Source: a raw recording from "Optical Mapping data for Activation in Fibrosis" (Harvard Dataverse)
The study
Voltage-dye optical mapping of paced atria from 7 animals (3 control, 4 with a history of persistent atrial fibrillation), each paced from four sites, so that activation can be compared between groups and pacing sites. Species, preparation, protocol and scale are inferred from a matching paper (Lange 2021).

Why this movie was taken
It is one recording of that collection, from an animal with at least 6 months of induced persistent atrial fibrillation, paced from the 'bottom' electrode (AV-groove side; may not match the screen side). It shows the epicardium of the left atrial roof of an isolated, perfused goat heart, with di-4-ANEPPS and blebbistatin to suppress contraction. Left: raw fluorescence. Right: same field, -dF/F against the first 40 ms, brighter = depolarised, black -0.4% to white 4.4%, smoothed in space and time. Drift and motion are uncorrected; dim areas are noisy. Field 17 x 17 mm, 85 µm per movie pixel; 500 frames, 1.98 ms each (6 camera frames averaged), a 1 s excerpt of an 8 s recording. Stimulus instants are not given; analysis windows from movie start are 83-153 ms (last regular S1 beat) and 263-343 ms (premature S2 beat; listed coupling 180 ms, unverified).

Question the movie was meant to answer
How does electrical activation move across this atrial surface during a regular and a premature paced beat?

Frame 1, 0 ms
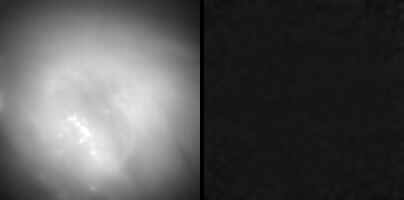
The atrial myocytes of this left atrial roof form a thin, electrically coupled sheet, and they appear to be in diastole, waiting for the next paced beat. Normally, a stimulated myocyte opens its sodium channels, depolarises within a few milliseconds, and passes current through gap junctions to its neighbours, so activation travels as a wave, usually faster along the fibres than across them. Potassium currents then repolarise each cell, and sodium channels must recover before it can fire again.

The experiment probes that chain with a regular S1 beat and then a premature S2, which should reach some cells before full recovery. After months of atrial fibrillation, atria elsewhere show shortened refractoriness and fibrosis that separates muscle bundles; whether either distorts conduction here is still to be seen. Blebbistatin uncouples contraction from excitation, so di-4-ANEPPS in the membranes can report voltage.

The voltage map is evenly near zero, with no wavefront or depolarised patch, which fits a resting sheet. Because each site is referenced to its own first 40 ms, this flatness shows no departure from baseline rather than an absolute resting potential. The uneven raw fluorescence probably reflects dye loading, illumination and surface curvature, not voltage differences.

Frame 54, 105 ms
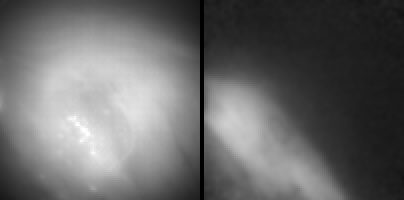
The sheet has left diastole: the last regular S1 beat has entered along an oblique band of myocytes. The cells stayed at rest through 87 ms. By 91 ms the first had depolarised in small streaks at one field margin, one at the foot of the band and a fainter one in the weak-signal corner beside it. The upstroke then ran the length of the band in about 10 ms, while the band widened to 4-5 mm. Such a rapid relay fits sodium-channel upstrokes passed on through gap junctions.

The apparent lengthwise speed, more than 1 m/s, is high for atrium. Fibres running along the band would favour fast spread, but the front may also have arrived nearly broadside or surfaced from deeper muscle, so this is not a true conduction velocity. The flank facing the resting tissue advances more slowly, roughly 0.4 m/s near the band's leading end and only 0.1-0.2 m/s near its foot. That would suit slower conduction across fibres.

The corner tissue is only partly bright. Repolarisation so soon is unlikely; weak signal or non-muscle tissue such as fat is likelier. The band's orientation may follow fibres or simply the front's shape, so it is not yet evidence of fibrosis.

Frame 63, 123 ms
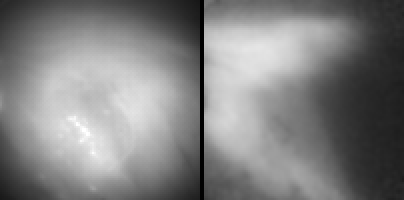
The S1 wave is now advancing very unevenly: it runs quickly through one limb of the roof while barely moving along the other side. Between 107 and 123 ms, newly depolarised myocytes carried the leading tip about 8-9 mm, roughly 0.5 m/s, away from the leading end of the band. Broadside to that limb, the front crept only about 4-5 mm. The faster limb may follow a well-coupled fibre bundle, though these are apparent surface speeds.

The band's long flank facing the resting tissue hardly advanced near the band's foot, only about 1 mm in these 16 ms. This may be a line of block or very slow conduction, from poor coupling, fibre geometry or fibrosis; non-muscle tissue is an alternative. In the angle between band and limb the signal has risen to about half the band's, with an upstroke roughly twice as slow, so it could be weak or delayed activation, or scattered light. Whether the tissue beyond fires later will help decide. The corner behind the band stayed only partly bright, making simple late activation there less likely.

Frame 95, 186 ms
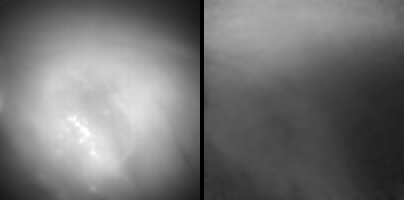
The roof has finished conducting S1 and is now repolarising, with the band leading. First, myocytes in the fast limb carried the wave another 3-4 mm, to the field's far edge, by about 133 ms, while activation crept outward across the limb's near side until about 145 ms. By 186 ms the band has lost some 60% of its signal, whereas the limb keeps about two thirds.

Potassium currents outlasting waning calcium current probably drive this fall. The band's action potential lasts about 75 ms at half height and 105-120 ms to 80% repolarisation. That half-duration is not shorter than in the two control roofs of this dataset, so it gives no sign of AF shortening. Most of the limb lasts nearer 85 ms at half height, so its lag exceeds its roughly 20 ms later activation and hints at uneven action potential duration.

The tissue beyond showed only a drawn-out rise to about 0.5%, without a distinct upstroke. Light scattered from active neighbours could explain it, and slow conduction there is not evident; block or muscle-poor tissue remains possible. The half-bright angle rose more slowly than the band and outlasts it, keeping over half its peak, which favours weak activation of its own over light scattered from the band.

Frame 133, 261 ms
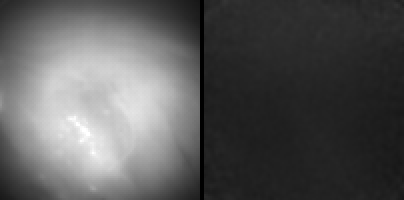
The sheet has almost completed its S1 action potential and is nearing electrical diastole, with no S2 wave yet visible. The band fell to about a seventh of its peak by 224 ms and is now within a few percent of rest. The myocytes in the fast limb repolarise last: their signal fell smoothly, receding from the band side toward the outer margin, but still holds about a sixth of its peak at 249 ms and a tenth at 261 ms. This decline probably reflects delayed-rectifier current giving way to inward-rectifier current, which settles each cell at rest.

The limb's later firing explains most of its lag, but not all: at half height its action potentials last about 10 ms longer than the band's. Uneven potassium or calcium currents could do this, though a surface signal cannot say which.

The tissue beyond the band kept only its faint, slow signal, and nothing re-excited, so S1 left no visible re-entry. The limb has had the least time at rest, and the angle also recovers late. If their sodium channels are still recovering, S2 should slow or fail there first, though voltage alone cannot show that.

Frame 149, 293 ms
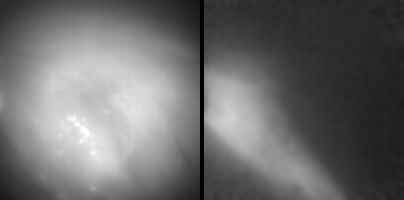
The premature S2 wave has now captured the roof, entering from the same margin as S1. First activity appeared at the band's foot near 273 ms, and at 277 ms myocytes lit up in two separate streaks along the band, with about 3 mm of dimmer tissue between them. By 283 ms that gap had depolarised too, forming one continuous band whose upstroke ran from foot to leading end in under 10 ms. A front could have arrived nearly broadside through the weak-signal corner, or broken through from deeper fibres; a surface map cannot decide.

The band fired about 180 ms after S1, matching the listed coupling, so its sodium channels had recovered enough to respond. Its long flank again barely advanced near the foot, under 1 mm in 10 ms, which points to a fixed feature such as a bundle edge, fibrosis or muscle-poor tissue. Prematurity seems to add to it: the flank now lies about 1 mm short of where S1 had reached at the same stage, and more than that toward the angle. Incomplete recovery would weaken sideways spread in this way.

From the band's other end, a graded front is starting toward the limb, perhaps more slowly than S1, but it is too early to say.

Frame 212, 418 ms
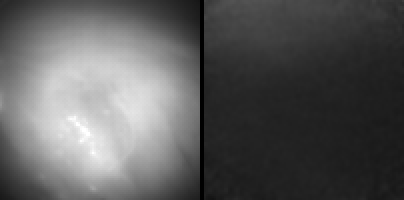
The premature S2 wave has crossed the roof by nearly the same route as S1 but recruited less tissue, and the sheet is now mostly repolarised. Between 293 and 313 ms, myocytes in the fast limb carried the front roughly 10 mm, again about 0.5 m/s. By 335 ms it had reached the field's far margin, and the outer strip of the limb had filled in. Relative to the band, this is only 2-4 ms later than S1, so the limb's sodium channels had probably recovered enough for near-normal conduction.

The angle did not recover as well. Its depolarisation was about 40% smaller than during S1, against a 10-20% loss in the band and most of the limb, and the activated area shrank by about a fifth. The edge of detectable activation fell 1.5-2 mm short of S1's along the flank. Two control roofs in this dataset lost signal more evenly with S2. Refractory or poorly driven muscle in the angle, which repolarised late after S1, is a likely cause; failure of a deeper layer is another.

The band then faded first, to about a fifth of its peak by 376 ms and a tenth by 396 ms, while the limb still keeps about a fifth at 418 ms. The tissue beyond stayed nearly dark again, so a fixed barrier or muscle-poor core seems likely there, with a border that depends on recovery. No wave returned, and S2 started no visible re-entry.

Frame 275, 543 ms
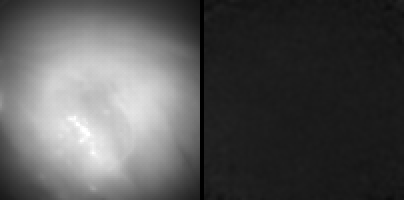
The atrial sheet has finished its S2 action potential and settled into electrical diastole. The fast limb's myocytes again repolarised last: their signal was faint at 440 ms, barely detectable by 459 ms, and has stayed flat since about 479 ms. Measured from each local upstroke, S2 repolarised slightly sooner than S1: to 80%, by roughly 5 ms in the limb and 5-15 ms in the band. That is the usual response of a cell excited after a short rest, when calcium current has recovered less fully. Inward-rectifier current is probably now holding the cells at rest.

No further wave crossed the roof, whether paced, spontaneous or returning, and no late depolarisation rose from the tail. A premature beat can start re-entry when uneven recovery or conduction lets a wave turn back. Here, about 0.5 m/s and an action potential of 100-115 ms to 80% repolarisation imply a rough wavelength of 5-6 cm, larger than this field, so a circuit would probably need slower conduction, shorter refractoriness or more tissue. Neither the persistent dark region nor S2's weaker response at its border anchored a visible one.

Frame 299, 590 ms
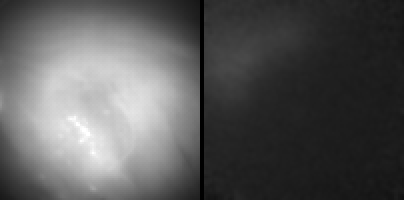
A third activation is just starting, and not where S1 and S2 entered. It ends a quiet diastole of about 110 ms since the limb went flat. The myocytes were still at baseline at 582 ms; by 590 ms a weak signal of under 1% forms a streak of roughly 8 mm from the band's limb end into the limb's root. The band's foot, where S1 and S2 came in, is still at rest. The cells are probably at the foot of their sodium-channel upstroke, softened by temporal smoothing and perhaps by signal from deeper fibres.

This beat comes about 300 ms after S2 passed the same tissue and about 500 ms after S1 entered the field. The S1 train is listed at 500-600 ms, so timing alone would allow a paced beat, but the new entry site argues against the same electrode capturing by the same route. A spontaneous focus or a wave arriving from outside the field is possible; direct re-entry from S2 is less likely after so long a silence.

The near-simultaneous rise suits a broadside front or a breakthrough from below. The band's lower half and the tissue beyond the flank are still resting, so this better-rested beat can test whether the flank stops it again.

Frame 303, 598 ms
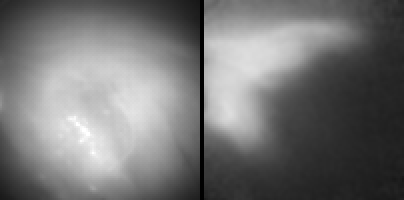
The myocytes of the limb's root and the upper band have now fired, and the third beat is running along the band in the reverse direction to S1 and S2. From 590 to 598 ms their signal climbed from under 1% to more than 3%. That is slower than the 1-2 ms sodium-current upstroke of a single atrial cell. Optical upstrokes from whole hearts are generally slower than microelectrode ones, probably because each site averages a volume of tissue [PMC6798176]; temporal smoothing adds to it.

Activation is leaving both ways. Toward the far end of the limb the front advanced nearly 6 mm in the last 6 ms, an apparent 1 m/s; down the band, a narrow tongue gained about 3-4 mm in 4 ms, near 0.9 m/s. Both exceed the 0.5 m/s of earlier limb conduction. Longer rest could help by restoring sodium current, but a front surfacing nearly broadside would also look faster.

The band's foot is still at rest. Along the edge facing the angle, activation has moved little while the cells behind brightened severalfold, and the angle shows only a faint glow, probably scattered light or weak, early activation.

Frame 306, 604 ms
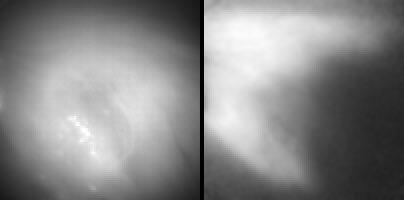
The third beat is now filling the far limb, running down the band toward its foot, and entering the angle between them. The limb's myocytes carried the leading tip at an apparent 0.6 m/s to the field's far margin. The tongue in the band advanced about 4-5 mm in 6 ms, near 0.75 m/s. It travels against the direction of S1 and S2, so the band conducts well both ways, as expected of coupled muscle whose fibres may run along it. Longer rest could restore sodium current, but smoothing or deeper fibres firing just ahead may inflate these figures.

In the angle, partial depolarisation spread roughly 4 mm from the band, levelling out before an abrupt outer edge. Scattered light alone seems unlikely to reach so far or rise so much, so activation probably does pass there, perhaps through sparse or deeper muscle. Surface glare probably makes the thin dim streak there, which is therefore poor evidence of block. Tissue beyond the angle remains near rest, and whether the partial signal strengthens or stalls is still open.

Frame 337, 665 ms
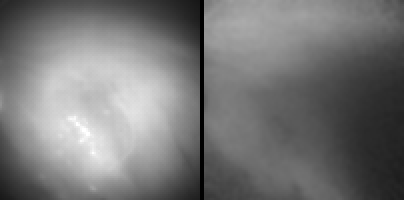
The third beat has finished crossing the roof, and its myocytes are now repolarising. By 614 ms activation had filled the far limb and left the field through the band's foot. The angle's partial signal rose to about half the band's and went no further, so the wave stalls there, perhaps in sparse or deeper muscle that ends or couples poorly. Recovery matters at this border: after roughly 300 ms of rest the angle responded nearly twice as strongly as to S2, and the detectable edge reached at least as far as in S1. The tissue beyond rose by only about 0.6% even now, which makes refractory block an unlikely reason for the dark core.

The band's signal began falling within about 20 ms of its upstroke and declined steadily without a clear plateau. Reduced L-type calcium current and stronger inward-rectifier current can produce such short, triangular action potentials after AF, but the control roofs in this dataset have equally brief signals, so that cause is not shown here.

By 665 ms the band holds about half its peak, the limb slightly more than 60%. The limb fired before most of the band, so repolarisation does not simply follow activation: the limb's action potentials are longer, about 80 against 65 ms at half height. No returning wave is visible.

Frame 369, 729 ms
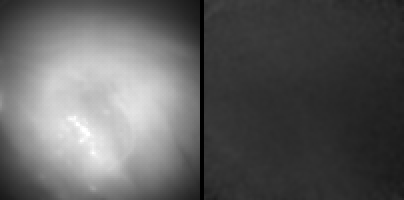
The atrial sheet has nearly completed repolarisation of the third beat and is returning to diastole. Signal in the fast limb fell quickly until about 707 ms, then more slowly, while the lower band signal faded alongside it. By 729 ms their difference is almost gone and only a faint residue remains, slightly stronger in the limb. The fall is smooth across neighbouring myocytes, as expected when each cell repolarises through its own potassium currents while gap junctions even out local differences. The slow tail may be late repolarisation, though baseline drift contributes.

Despite about 300 ms between beats rather than 180, this action potential is little longer than S2's, by only about 2-4 ms to 80% repolarisation in the band and limb. The residue about 140 ms after the local upstrokes is somewhat larger than S2's, but drift clouds that last part. In human persistent AF, shortening of the action potential at fast rates is blunted [PMC4795605]; two beats in one heart cannot show that here.

The tissue beyond the flank stayed quiet, and no wave returned.

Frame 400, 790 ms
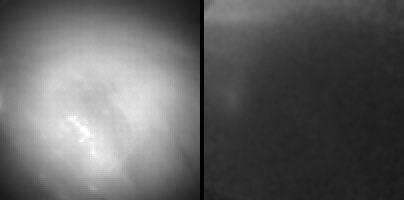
The sheet has recovered and now faces a fourth activation, arriving from the limb's side as the third beat did rather than through the band's foot as S1 and S2 did. The third beat's residue faded through about 760 ms and the myocytes rested until 780 ms, when a faint rise appeared along one margin. By 790 ms that outer margin of the limb and its corner had risen to roughly 2%, and a weaker arm of about 1% reached some 8 mm into the field along the adjoining side. The earliest activity has moved further into the corner than in the third beat.

This wave comes about 200 ms after the third beat entered, much sooner than the listed 500-600 ms train would give. A spontaneous beat is possible; so is the third wave returning through tissue outside the field, since 170 ms at 0.5 m/s would allow a path of 8-9 cm. Faster pacing by another route is not excluded. Extra beats also follow S2 in the control hearts of this dataset, so they are not in themselves a sign of AF remodelling.

The arm's fast, uneven rise could reflect a broadside front or deeper fibres firing first. Whether the wave runs down the band from its limb end will show if the third beat's reversed route is repeated.

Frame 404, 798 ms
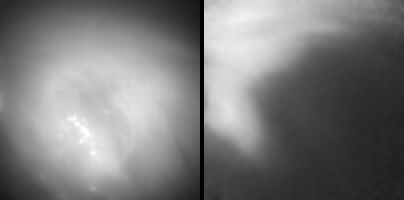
The fourth wave has now fully depolarised the corner it entered and is already running down the band from its limb end. From 790 to 798 ms, the corner's myocytes rose from about 1-2% to nearly 4%, almost together over several millimetres, again suiting a broadside front or breakthrough from below. A small patch near the arm's end was briefly brighter than the tissue separating it from the margin, so deeper fibres probably fired ahead there.

From that patch, a tongue advanced about 6 mm in 8 ms, roughly 0.7 m/s, along the upper band and toward its foot, the route the third beat took and the reverse of S1 and S2. The limb is firing almost broadside from its outer margin, with its far end half-risen. At the bend between the tongue and the diagonal front, activation moved less than 1 mm after 794 ms. Resting tissue there receives current from both sides, which would normally speed conduction, so its lag suggests fibre direction, poor coupling or sparse muscle.

The band's foot, the angle and the tissue beyond are still resting. A repeated route does not identify the source, so re-entry, spontaneous firing and pacing all remain open.

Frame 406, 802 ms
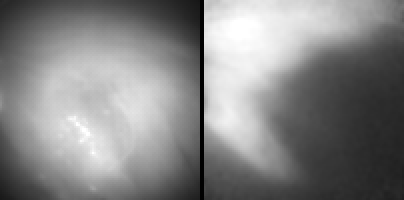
The fourth wave is still led by its tongue, whose myocytes relayed depolarisation almost 3 mm further down the band in 4 ms, again near 0.7 m/s. Elsewhere the diagonal front moved less than 1 mm, perhaps 0.2 m/s. A tip outrunning its sides fits conduction along well-coupled fibres, with slower transverse spread, though wave shape alone could exaggerate the contrast.

The tongue's two sides behave differently. Its inner side is graded and widening, and partial depolarisation has begun to fill the bend: current is entering, but the tissue responds weakly or slowly. The outer side stays abrupt and nearly straight, bordering the corner that has given only a weak signal in every beat. A bundle edge, poor coupling, muscle-poor tissue or a weak optical signal is plausible there, and 4 ms cannot establish block.

The corner where the wave entered is still brightening, probably as deeper layers fire, and the limb is filling. The band's foot, most of the angle and the tissue beyond remain near rest, leaving the wave's origin unsettled.

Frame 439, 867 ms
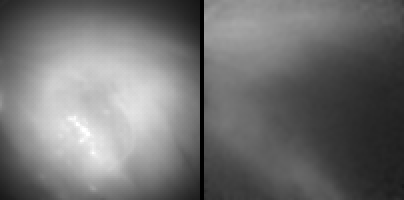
The fourth wave has completed its passage and the myocytes are now repolarising. Between 802 and 812 ms the tongue covered the last 4 mm or so to the field's edge, about 0.4-0.5 m/s, while the limb filled in. It left through the band's foot, where S1 and S2 had entered, so travel along the band was reversed, as in the third beat. That still does not separate re-entry from spontaneous or paced firing.

The angle again depolarised only partly, about a quarter less than in the third beat, which had followed a longer rest. The tissue beyond stayed nearly dark. Repeated failure of waves running either way along the band argues against one-way block and favours sparse or poorly coupled muscle in the core, while the weaker angle suggests that its border also depends on recovery.

The entry corner and limb, although activated no later than the band, retain more of their own peak: about 60% in the corner and 56% in the middle limb, against 44-51% in the band. Longer action potentials there, rather than later firing or simply a larger signal, would explain this. The limb's far end, near 47%, does not share the difference. No returning front is visible.

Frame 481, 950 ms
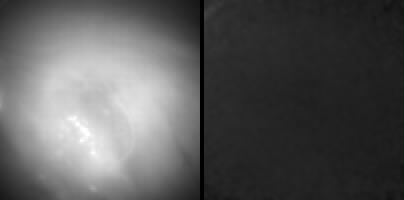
The sheet has finished repolarising after the fourth wave and is back in electrical diastole. The myocytes' signal fell fastest until about 909 ms, most steeply in the limb and entry corner, which had the most left to lose. By 923 ms only a faint trace remained, and since 937 ms the field has been essentially flat, probably with inward-rectifier current holding the cells at rest.

The middle limb fired together with the upper band and some 10 ms before the band's foot, yet did not recover sooner. At half height its action potentials lasted nearly 80 ms, and the entry corner's about 85 ms, against 60-65 ms in the band. The limb also lasted longer in S1 and S2, when it fired later, and in the third beat, when it fired early. A difference that survives a change of direction probably belongs to the tissue, though blending of layers could contribute.

No new wave has entered and the tissue beyond the flank stayed quiet. This silence does not yet exclude re-entry: a circuit repeating the previous interval of about 200 ms would not return until roughly 980-990 ms.

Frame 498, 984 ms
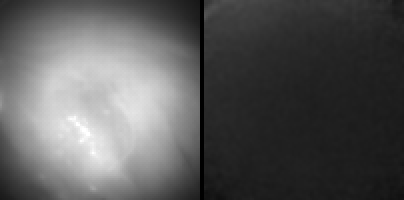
A fifth activation appears to be starting, after about 40 ms of electrical diastole. The myocytes stayed at baseline until about 978 ms. By 984 ms a diffuse rise of perhaps half a percent spans some 7-8 mm along one margin and its corner, fading within 3-4 mm of the edge. It is stronger and more coherent than the preceding flicker, so it is probably the foot of sodium-channel upstrokes, blurred by smoothing or coming from deeper fibres.

This onset falls about 200 ms after the fourth wave, as a repeating circuit would predict, and the third and fourth waves were also about 195-200 ms apart. The listed S1 train runs at 500-600 ms, so simple resumption of it does not explain this spacing. A rapidly firing focus, a circuit outside the field or faster pacing would all suit, so timing alone does not favour re-entry. The rise is near a corner, as the fourth wave's was, but is too faint to settle its route. The rest of the sheet, including the tissue beyond the flank, is still quiet.

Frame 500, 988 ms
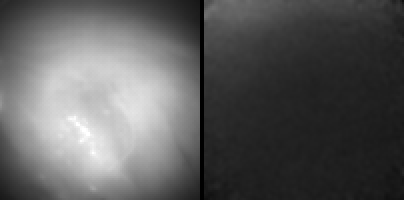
A fifth activation is now confirmed: the myocytes along one margin and its corner are depolarising further, roughly doubling their signal to perhaps 1.3% in 4 ms. The rise strengthened at each sample and spread, faintly, further along both adjoining edges while reaching a few millimetres deeper, so it is not flicker. These cells are probably early in their blended upstroke, with sodium current and gap-junction current recruiting neighbours. Because the front is so graded, and smoothing can bring a rise forward in time, its advance gives no trustworthy speed.

The middle of the sheet and the tissue beyond the flank are still at rest, and the excerpt ends here, so this wave's route and its origin in pacing, a focus or re-entry remain unknown. For the two beats the experiment targeted, the answer is clearer: S1 and S2 entered at the band's foot and took nearly the same route, with about 0.5 m/s in the limb. Both failed to activate the tissue beyond the flank, which favours fixed structure in that core. S2, however, activated the bordering angle about 40% less strongly and stopped 1.5-2 mm short of S1, so prematurity moved the border.

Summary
The atrial myocytes are coupled by gap junctions, so sodium-channel upstrokes relay activation as a wave, and potassium currents return each cell to rest. S1 entered at the foot of an oblique band near 91 ms, ran the band's length in about 10 ms, then crossed a limb of the roof to the field's far edge by 133 ms. The band was nearly repolarised by 261 ms, when the limb still held a tenth of its signal. S2 entered at the same foot near 273 ms, about 180 ms after S1, followed much the same route by 335 ms and faded by about 479 ms.

A third beat (from about 588 ms) began near the limb's root and ran down the band in reverse. A fourth (780-812 ms) entered through the corner beside the limb and also ran down the band, and a fifth began nearby at 984 ms. The tissue beyond the flank never showed more than a faint, slow signal of about 0.6%.

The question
S1 and S2 took nearly the same path: along the band from its foot, apparently above 1 m/s, then through the limb at about 0.5 m/s (105-133 ms for S1; 277-335 ms for S2). Prematurity delayed the limb by only 2-4 ms. It did shrink the activated area by about a fifth: the angle between band and limb depolarised about 40% less, and the detectable edge fell 1.5-2 mm short of S1's. Neither beat visibly turned back.

The movie answers the question partly. The surface route is clear, but stimulus times, deeper layers and true conduction velocity are not. The band's action potentials, about 75 ms at half height in S1, are not shorter than in this dataset's two control roofs that were compared. One AF animal and one pacing site cannot show that remodelling or fibrosis caused the pattern.

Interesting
1. *Entry shifts after S2.* Beats three to five came from the limb's side, the last two at about 200 ms intervals, too short for the listed S1 train. A focus, wider re-entry or different pacing could explain this. Extra beats also follow S2 in control hearts here, so they do not mark AF. The reversal is clear, its cause unknown. The stimulus log, the full recording and wider or endocardial mapping would test it.

2. *A silent core with a border that depends on recovery.* The core stayed nearly dark from both directions despite bright raw fluorescence, so fat, scar or uncoupled muscle may lie there; fat can separate muscle bundles on the human atrial roof [PMC11993803]. The angle responded most after the longest rest between these beats and least to S2, which suggests marginal, slowly recovering muscle. I am moderately confident of both. Local electrograms, direct pacing, graded coupling intervals and histology would test them.

3. *Longer action potentials in the limb.* Apart from its far end, the limb outlasted the band by roughly 10-15 ms at half height in all four beats, whichever fired first. Uneven potassium or calcium currents could cause this; blending of layers is an alternative, so confidence is moderate. Microelectrodes would test it.

